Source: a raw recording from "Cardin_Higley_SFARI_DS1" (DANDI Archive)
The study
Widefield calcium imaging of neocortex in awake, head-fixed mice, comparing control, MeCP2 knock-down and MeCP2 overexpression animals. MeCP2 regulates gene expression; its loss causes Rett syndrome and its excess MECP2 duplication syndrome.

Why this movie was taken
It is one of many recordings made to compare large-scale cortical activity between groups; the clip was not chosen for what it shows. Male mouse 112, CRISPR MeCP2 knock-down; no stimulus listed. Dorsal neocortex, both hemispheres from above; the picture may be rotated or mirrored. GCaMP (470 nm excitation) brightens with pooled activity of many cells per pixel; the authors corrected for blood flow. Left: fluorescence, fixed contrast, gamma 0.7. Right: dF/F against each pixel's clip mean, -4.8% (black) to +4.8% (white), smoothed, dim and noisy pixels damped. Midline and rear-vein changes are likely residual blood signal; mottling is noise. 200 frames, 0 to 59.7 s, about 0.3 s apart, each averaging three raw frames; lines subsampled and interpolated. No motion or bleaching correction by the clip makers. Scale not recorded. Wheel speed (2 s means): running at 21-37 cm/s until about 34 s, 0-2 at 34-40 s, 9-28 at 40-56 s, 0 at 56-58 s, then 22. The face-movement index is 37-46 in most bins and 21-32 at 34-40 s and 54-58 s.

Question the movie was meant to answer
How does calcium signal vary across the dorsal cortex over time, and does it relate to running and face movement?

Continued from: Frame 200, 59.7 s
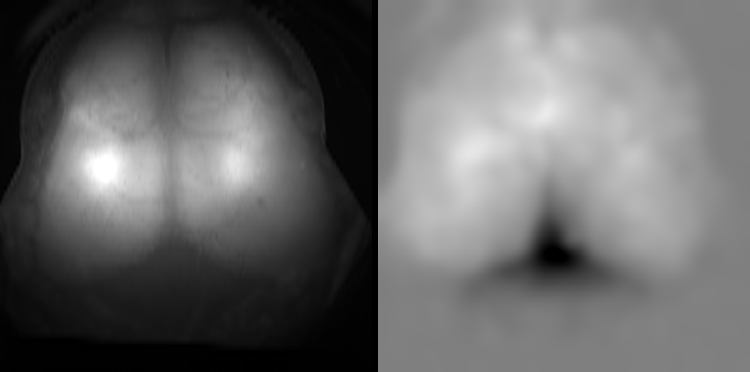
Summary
Cortical neurons pool sensory, motor and arousal-related input through local, thalamic and callosal circuits, and GCaMP reports their summed calcium. In this running mouse, activity rose and fell over about one to two seconds, usually in matching areas of both hemispheres, by a few percent around the mean. From 0 to 34 s these swings continued during uninterrupted running, with frontal, mid-cortical and posterior areas partly independent (12.0, 23.4 s). When running stopped, paired mid-cortical areas, probably limb somatosensory and adjacent motor cortex, fell about five percent or more below their mean (35.1–36.6 s) and stayed lowest among lateral areas until about 39.6 s. Around restart nearly all of dorsal cortex jumped within 0.3 s at 40.8 s, peaked by 41.4 s and collapsed by 42.3 s. A similar surge came at 45.0–45.9 s, when running was slow on average but no stop was recorded. A second, shallower stop-related dip (55.2–57.0 s) preceded another surge, peaking at 58.8 s. At 59.7 s most areas remained one to three percent raised. Arousal, limb feedback and self-motion vision are plausible drives, but none was isolated.

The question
The movie answers partly. Activity clearly varies over time and between areas: frontal and posterior cortex diverge at 12.0, 23.4 and 45.0 s, while most of the cortex is raised at 18.0 and 41.4 s. Running relates to it mainly at transitions: mid-cortex falls at both stops, and broad surges come near both restarts. Across two-second bins the mid-cortical signal correlates at about 0.6 with wheel speed and 0.8 with face movement, but the stops supply most of this; among running bins its correlation with wheel speed is near zero and with face movement weak. Wheel and face movement themselves correlate at 0.86, so their contributions cannot be separated. A clip of this mouse at rest fluctuates by nearly as much as the running before 34 s, so running is not required for the swings. Two-second bins hide which came first, and residual blood signal may inflate surges; sideways brain movement is too small to do so. In the same dataset a control mouse also shows a broad surge around a brief run, so the surge cannot be credited to MeCP2 knock-down.

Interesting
1. The surges involve most of dorsal cortex almost at once. Posterior cortex looks first at 40.8 s because it starts from a shallower low; all areas pass half of their rise within about 0.1 s. Posterior areas lead by one or two frames at 45.3 s, whereas mid-cortex rises slightly earlier at 57.9 s. A shared arousal or movement-onset signal could explain this. I am fairly sure there is no fixed order at this frame rate, less sure of the cause or true size, because blood changes at running onset brighten even calcium-insensitive GFP (PMC12119086). Test with faster imaging, frame-rate wheel and pupil records, darkness, and a calcium-independent reference channel.

2. Mid-cortical suppression outlasts typical running dips and partly recovers at 37.5 s before running resumes. Lost limb feedback plus a stopping-related inhibitory transient could explain this. I am fairly sure of the suppression but unsure of the mechanism, with only two stops. Test by aligning many stops, mapping limb areas, and recording inhibitory neurons.

3. Paired patches usually move together (correlation about 0.96) but sometimes separate: one rises alone at 1.5 s and its partner outlasts it at 2.4 s, one rises more at 42.9 s, and one outlasts its partner at 59.4 s. Limb-specific input or imperfect callosal coupling could explain this. My confidence is moderate to low. Test with limb tracking and callosal silencing, comparing genotypes across animals.

